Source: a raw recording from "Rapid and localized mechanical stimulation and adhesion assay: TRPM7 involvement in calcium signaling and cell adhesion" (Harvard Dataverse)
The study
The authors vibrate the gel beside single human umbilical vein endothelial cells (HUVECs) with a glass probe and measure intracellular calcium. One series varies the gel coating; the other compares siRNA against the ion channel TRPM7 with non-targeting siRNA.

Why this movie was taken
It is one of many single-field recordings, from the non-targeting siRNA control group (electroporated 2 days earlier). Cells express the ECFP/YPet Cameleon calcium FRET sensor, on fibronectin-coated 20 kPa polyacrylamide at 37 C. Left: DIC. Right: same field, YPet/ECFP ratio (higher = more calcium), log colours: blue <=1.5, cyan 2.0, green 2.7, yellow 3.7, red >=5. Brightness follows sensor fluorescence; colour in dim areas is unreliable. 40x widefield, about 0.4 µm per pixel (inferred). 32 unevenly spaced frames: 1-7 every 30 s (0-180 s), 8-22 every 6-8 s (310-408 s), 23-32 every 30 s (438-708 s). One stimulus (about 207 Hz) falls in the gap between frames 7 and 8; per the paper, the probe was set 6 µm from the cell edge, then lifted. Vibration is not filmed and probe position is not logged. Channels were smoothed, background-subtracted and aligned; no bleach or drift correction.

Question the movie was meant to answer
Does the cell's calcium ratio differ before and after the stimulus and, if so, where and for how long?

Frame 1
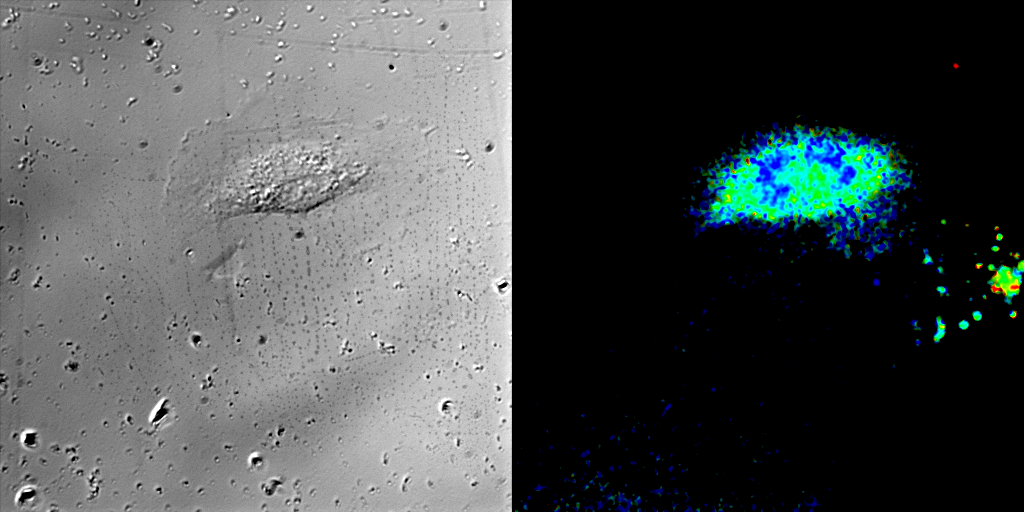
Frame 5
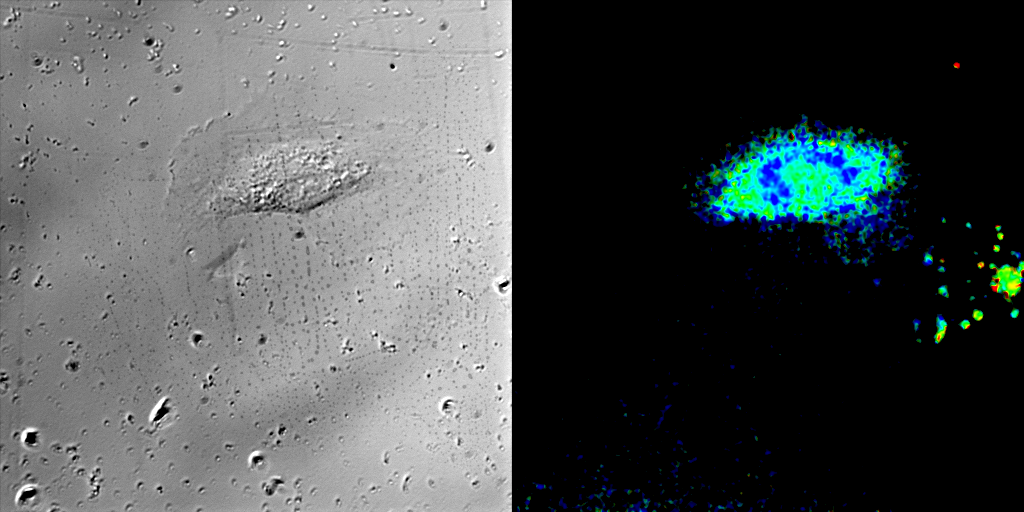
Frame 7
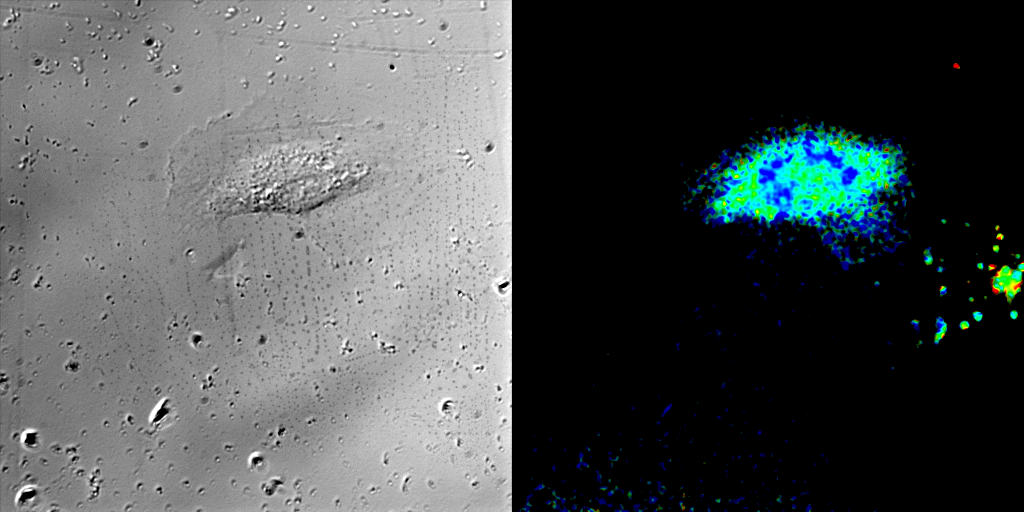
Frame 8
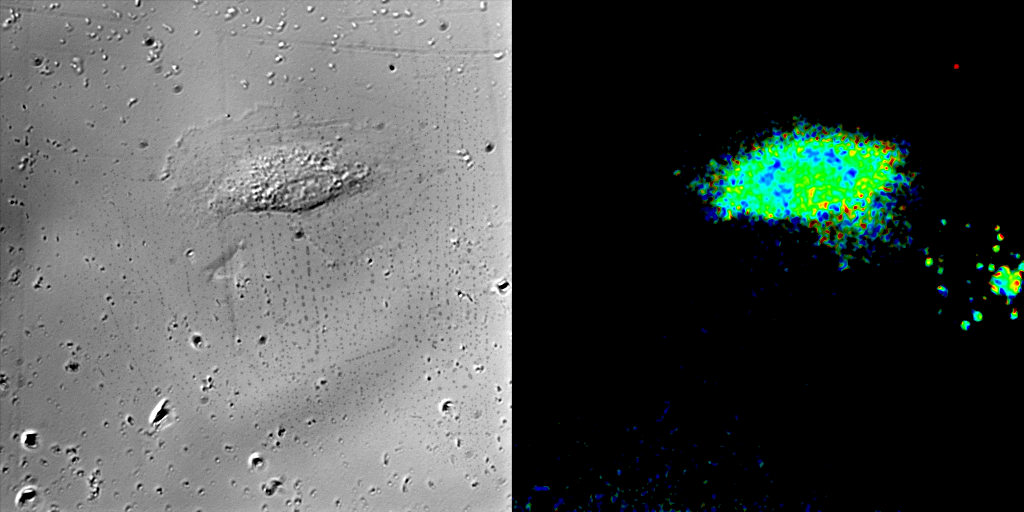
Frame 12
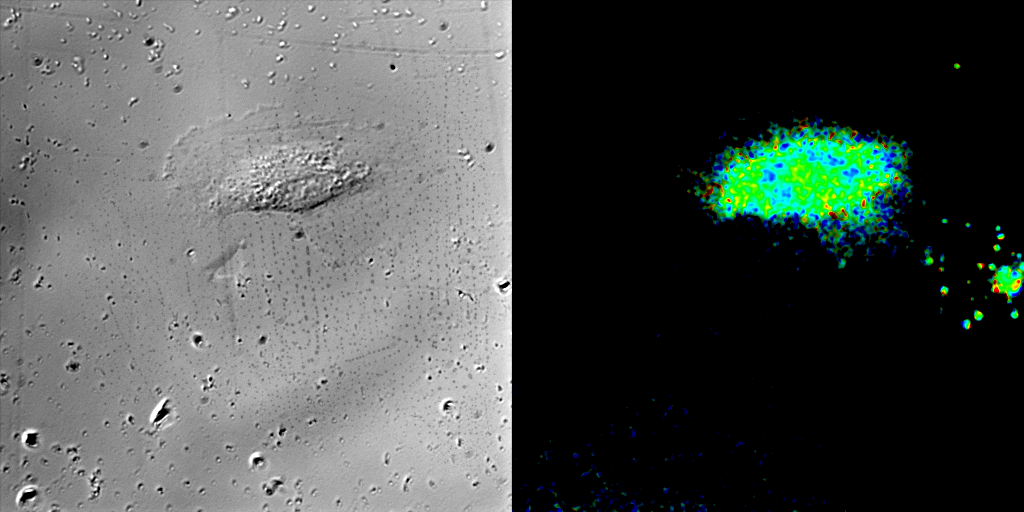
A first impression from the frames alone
Late end-to-end spread of calcium caught between the first two post-stimulus frames. Seen: at frame 8 the end facing the cleared gel is about 22% above rest and the far end about 7%. By frame 9, about 6 s later on the recording schedule, the far end is about 20% up, while the first end does not fall to match. A far end that rises without loss at the near end suggests continuing entry or relayed ER release rather than redistribution of a fixed calcium load. Known: earlier HUVEC vibration work inferred PLC- and ER-dependent spread. Inference: vibration came shortly before frame 8, or the whole-cell phase starts with a delay. Two frames cannot separate a travelling front from unequal local rates of rise.

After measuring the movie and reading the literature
Calcium rise lags at cell's far end
In the first picture of one cell after the gel beside it was shaken, calcium had risen about half as much at one end as at the end nearer the shaken gel, and the two ends matched within 6 to 13 seconds, but two or three pictures cannot show how it spread.

The claim rests on one event in one cell. The tests that would settle its mechanism, namely store or entry block in this cell, filming through the stimulus, and raw channels, cannot be run here.

After a brief vibration of the gel, this HUVEC's calcium ratio was about 17-23% higher and still slightly raised five minutes later. In frame 8 the rise was uneven: interior log-ratio changes were 0.114 at the left, 0.173 in the middle and 0.203 at the right. In frame 9 they were 0.185, 0.229 and 0.219, and by frame 10 the left was level. The long-axis difference is largest at frame 8 of all 32 frames with four masks. So the far-end lag is probably real, and it closes over 6-13 s.

The second half of the observation does not hold firmly. With the whole cell measured, the near quarter falls significantly between frames 8 and 9; only with an eroded mask does it stay level.

Debris disappears below and right of the cell between frames 7 and 8, marking the likely probe side. The calcium gradient points broadly that way but about 50 degrees off, and along the probe direction the far end does not rise significantly more than the near end.

Processing could have contributed. Channels were smoothed and aligned, and brightness is clipped. Debris suggests a vertical channel shift near 1 px at frame 8, and a rim fit allows about 0.5 px horizontally. Synthetic shifts change the interior by 0.002 or less, but clipping weakens that control. Focus, drift and illumination are stable from 8 to 9.

Among five other movies opened, a late far-end rise is clear in one and weak in one, with the near end falling in both. Fast levelling with a rising mean appears in none. The near-far difference halves in about 4 s here and 14-16 s in those two larger cells, whose near ends approach the colour ceiling.

The whole-cell mean rises between frames 8 and 9, favouring continued entry or relayed release over pure redistribution. But the mean also rises in the two more local responses, the ratio is not linear or thickness-weighted, and the diffusion estimate uses textbook constants. Relay is inferred, not shown; unequal local rates remain possible.

The source paper reports responses strongest near the probe. The nearest paper opened, PMC3203865, reports global responses in 80% of HUVECs, with captioned close, median and far traces, and makes them local with thapsigargin or U73122. What is left is a short lag in one cell: an ordinary example of known behaviour.

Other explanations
1. Unequal local rates of rise, no travelling front: about 23%. Two or three frames cannot separate this; the paper's strain falls with distance from the probe.
2. Redistribution of one calcium load: about 17%. For: near quarter falls with the full mask; the shell nearest the probe drops from 0.233 to 0.151 by frame 10; the ratio is non-linear and not thickness-weighted. Against: the whole-cell mean rises and levelling looks fast, though a larger diffusion constant than assumed would allow it.
3. Noise or channel misregistration at frame 8: about 13%. For: debris vertical dipole is unusual at frame 8 (-0.010 against about +0.004), the size of a 1 px vertical shift. The rim fit at frame 8 is off by -0.077 horizontally (z -1.7), about what a 0.5 px horizontal shift gives, though a real left-right gradient gives the same sign. Against: debris horizontal dipole is ordinary, and synthetic shifts of 0.5-1 px change interior regions by 0.002 or less; that control uses clipped brightness and may understate the effect.
4. Probe shadow or focus: about 2%. The shadow appears between 7 and 8 and does not change from 8 to 9; debris ratio falls after the stimulus.

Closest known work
Nearest: PMC3203865 (opened), same laboratory, HUVECs on gel with an improved Cameleon sensor and a vibrating probe. 80% of control cells gave global responses; the Fig 2 caption describes close, median and far time courses; global spread is attributed to stretch-channel entry, PLC/IP3 and ER release. Different: about 140 Hz horizontal vibration, probe 13 µm away, no siRNA, and no far-end lag given in the passages read. Left as new here: only a lag of 6-13 s in one cell, which its Fig 2 (not seen) may already show.
PMC4422584 (opened): source paper, mostly local responses.
PMC3531288 (not opened): calcium waves along chains of endothelial cells after mechanical stimulation.
PMC4337650 (not opened): force-induced ER calcium release in human mesenchymal stem cells.

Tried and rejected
- Focus, DIC drift and illumination as causes of the 8-to-9 change: rejected.
- Colour limits in this movie: at most 0.2% of cell pixels at the ceiling, and after the stimulus at most about 2% at the floor.
- Intensity weighting: not possible, 85-89% of cell pixels are clipped at full brightness.
- Misregistration: tested with debris dipoles, synthetic shifts and a rim fit; judged unlikely, not excluded.
- Wave speed: not estimated, too few frames.
- My first wording, that levelling took one interval and the near end did not fall: withdrawn after checks.
- A folder already in the sandbox (other7, 18 frames, identity inferred, refused by the viewer) was measured but not counted: it levelled in one step with near-end loss and no rise of the mean, which counts against treating fast levelling as a sign of relay.

